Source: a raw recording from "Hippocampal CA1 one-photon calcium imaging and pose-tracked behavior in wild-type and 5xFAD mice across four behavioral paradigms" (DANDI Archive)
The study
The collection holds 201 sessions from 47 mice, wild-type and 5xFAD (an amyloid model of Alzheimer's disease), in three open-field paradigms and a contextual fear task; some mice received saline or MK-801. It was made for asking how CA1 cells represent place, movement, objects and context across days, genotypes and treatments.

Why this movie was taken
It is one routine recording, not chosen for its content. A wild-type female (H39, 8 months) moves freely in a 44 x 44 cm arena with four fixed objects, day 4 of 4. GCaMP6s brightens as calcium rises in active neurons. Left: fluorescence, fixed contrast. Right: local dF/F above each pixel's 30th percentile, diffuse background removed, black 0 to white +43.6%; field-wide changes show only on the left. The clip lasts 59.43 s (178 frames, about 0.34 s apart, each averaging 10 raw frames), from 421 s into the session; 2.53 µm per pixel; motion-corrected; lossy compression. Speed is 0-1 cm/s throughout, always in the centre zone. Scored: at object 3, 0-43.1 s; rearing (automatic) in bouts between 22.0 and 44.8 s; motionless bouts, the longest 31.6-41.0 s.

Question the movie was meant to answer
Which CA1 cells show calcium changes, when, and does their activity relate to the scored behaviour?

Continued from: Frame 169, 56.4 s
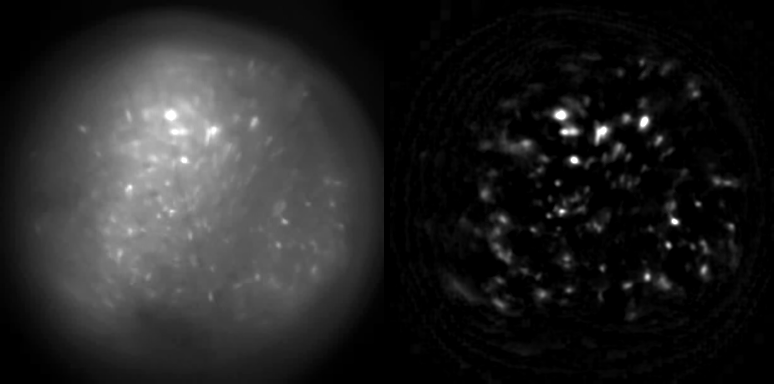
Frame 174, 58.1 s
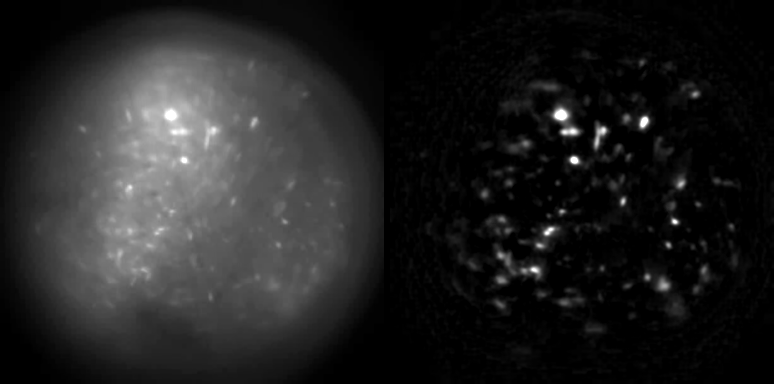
CA1 keeps its upper cells active while recruitment moves to the lower left, so the second wave overlaps with a new, local one. The upper-left cell and the pair below it barely dim through 58.1 s, while the upper-right cell loses about a fifth of its raw signal. Continued firing could sustain the first, but slow calcium clearance and saturated dF/F could hide a modest decline. Weaker central cells and the right-hand cell fade gradually.

After about a second with few additions, two touching cells left of centre switch on by 57.8 s and strengthen by 58.1 s. At 58.1 s, a compact cell sharpens within the diffuse lower-left patch, and two separate cells light up right of centre. That last step could reflect shared input, perhaps a ripple, but the touching cells' earlier start argues against one volley for all.

The streaked upper cell's compact end dims while its shaft persists, supporting two sources, though tissue shift remains possible. The lower-left crescent weakens. A motionless bout is scored from 57.7 s, and the touching cells appear as it begins. Stillness favours ripples and other internal drive, but one coincidence cannot show that it triggered these cells, and no rearing or object visit is scored.

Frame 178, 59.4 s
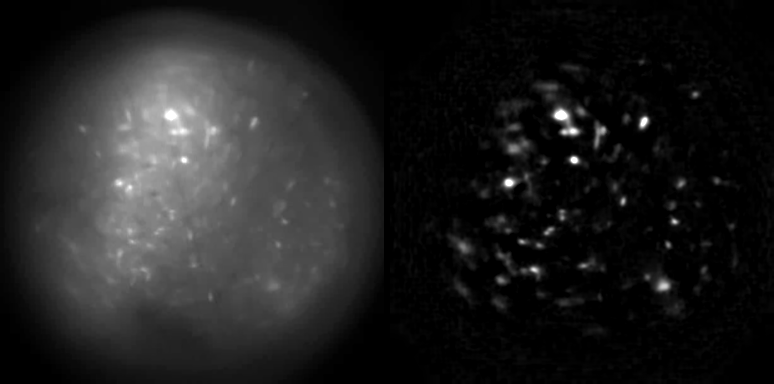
CA1 ends the clip still handing activity from one set of cells to another, but with about twice as many clearly active cells as at the start. A left cell, only weakly active since about 56.8 s, jumps at 58.8 s and climbs to 59.4 s, clear in raw fluorescence too. The rise over about a second suggests several spikes or bursts, though slow sensor kinetics contribute. Meanwhile the two touching cells, the lower-left compact cell and those right of centre fade as calcium clears, and the upper cells barely dim. A small lower-central cell joins by 59.1 s.

Diffuse patches grow at the upper left by 58.8 s and the lower-left margin by 59.4 s, perhaps neuropil or deeper cells; tissue shift could add to them. The mouse is scored motionless until 59.3 s, so movement is not needed for the left cell's onset.

Overall, activity turned over while speed stayed near zero, before, during and after scored object contact, rearing and immobility. Rearing and posture changes may have modulated it, but one minute cannot establish that any cell codes them. Ripple-related drive is possible but untested without electrical recording; in other work most synchronous CA1 calcium events did not coincide with ripples [PMC6435325].

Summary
CA1 kept a sparse, shifting set of cells active while the mouse stayed almost still. Firing admits calcium, which GCaMP6s reports as a fast rise and a slower fade (half gone in roughly 2.4-6 s), so each frame mixes new bursts with the remains of old ones. From 0 to 21.8 s, at object 3, small sets took turns, with a grouped rise at 9.1-9.7 s during immobility. Many cells joined just after the first rearing onset (22.5-24.8 s), then activity fell, much of it while rearing was still scored. A strong upper-central burst and a smaller grouped recruitment came at 30.6 s, after the second rearing onset and before the longest immobility. During that bout activity reached its minimum near 35.6 s, then widened by 40.3 s as the left cell fired again. A large group joined at 44.0-45.7 s and gathered into clusters by 46.7 s; activity then moved to right-of-centre cells by 49.7 s. Two further waves (54.1 and 55.7-56.4 s, the busiest moment) and a new left cell (58.8-59.4 s) closed the clip. Fluorescence of the whole field also swelled by 12-18%, peaking near 15.0, 23.5 and 45.0 s; shared neuropil activity, blood volume and focus cannot be separated here. Successive inputs probably drove the cells; ripples may have contributed, but in other work only about one in eight synchronous CA1 calcium events coincided with one [PMC6435325].

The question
Partly answered. The movie shows which cells changed and roughly when: the left and lower-left cells at 16.5 s, the upper-central and lower-right cells at 32.2 s, the upper and chain clusters at 46.7 s, and the upper, upper-right and left cells at 59.4 s. Several cells rose together, at or just above what independent timing would give, near 9.4, 23.2, 44.7 and 56.1 s. The link to behaviour is not clear. Two of these came near rearing onset or offset, but one came during immobility without rearing and one with no scored change. Rearing was scored for most of 22-44.8 s, overlapping most of the 31.6-41.0 s immobility, so the two cannot be treated as opposites and the automatic label may be unreliable. Fewer cells were clearly active in rearing-scored frames (about 12 against 20), but the same score shifted in time often gives as large a difference. Field-wide fluorescence was slightly lower during immobility. Near-zero speed rules out locomotion as the main driver, and so few bouts prevent any claim of coding.

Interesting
1. The same cells return. A cell right of the upper-central one fires five times between 25.2 and 38.6 s, across rearing and immobility; the upper-central position is active at 0.0 and 32.2 s, and the upper-left cell is strong at 46.7 s, dims, and is strong again at 59.4 s. A recurring ensemble, perhaps replay, could explain this, or simply high excitability. Recurrence is well supported; replay is a guess. Test it with extracted traces, shuffled controls and simultaneous electrical recording.

2. One left cell looks weak in dF/F at 32.2 and 46.7 s although its raw fluorescence is high. This does not show a high resting baseline: the cell was dimmer at 0-6 s, switched on at 7.1-7.4 s and stayed bright for much of the clip, so its own activity raised the baseline used for dF/F. Its raw signal at 32.2 and 46.7 s still stands well above its early level, so calcium was probably raised. It could be a pyramidal cell or an interneuron with sustained firing. Test it with cell-type labels, a baseline from quiet periods and a calcium-independent reference fluorophore.

3. Neighbours sometimes join together (the upper and chain clusters, 45.0-46.7 s) yet later separate, as when the lowest chain cell rises at 48.7 s. In other work CA1 place and object cells show no local map [PMC12933062], so local shared input is only one option and overlapping out-of-focus light another. Confidence is low to moderate. Test it with two-photon imaging and distance-dependent correlations after demixing.

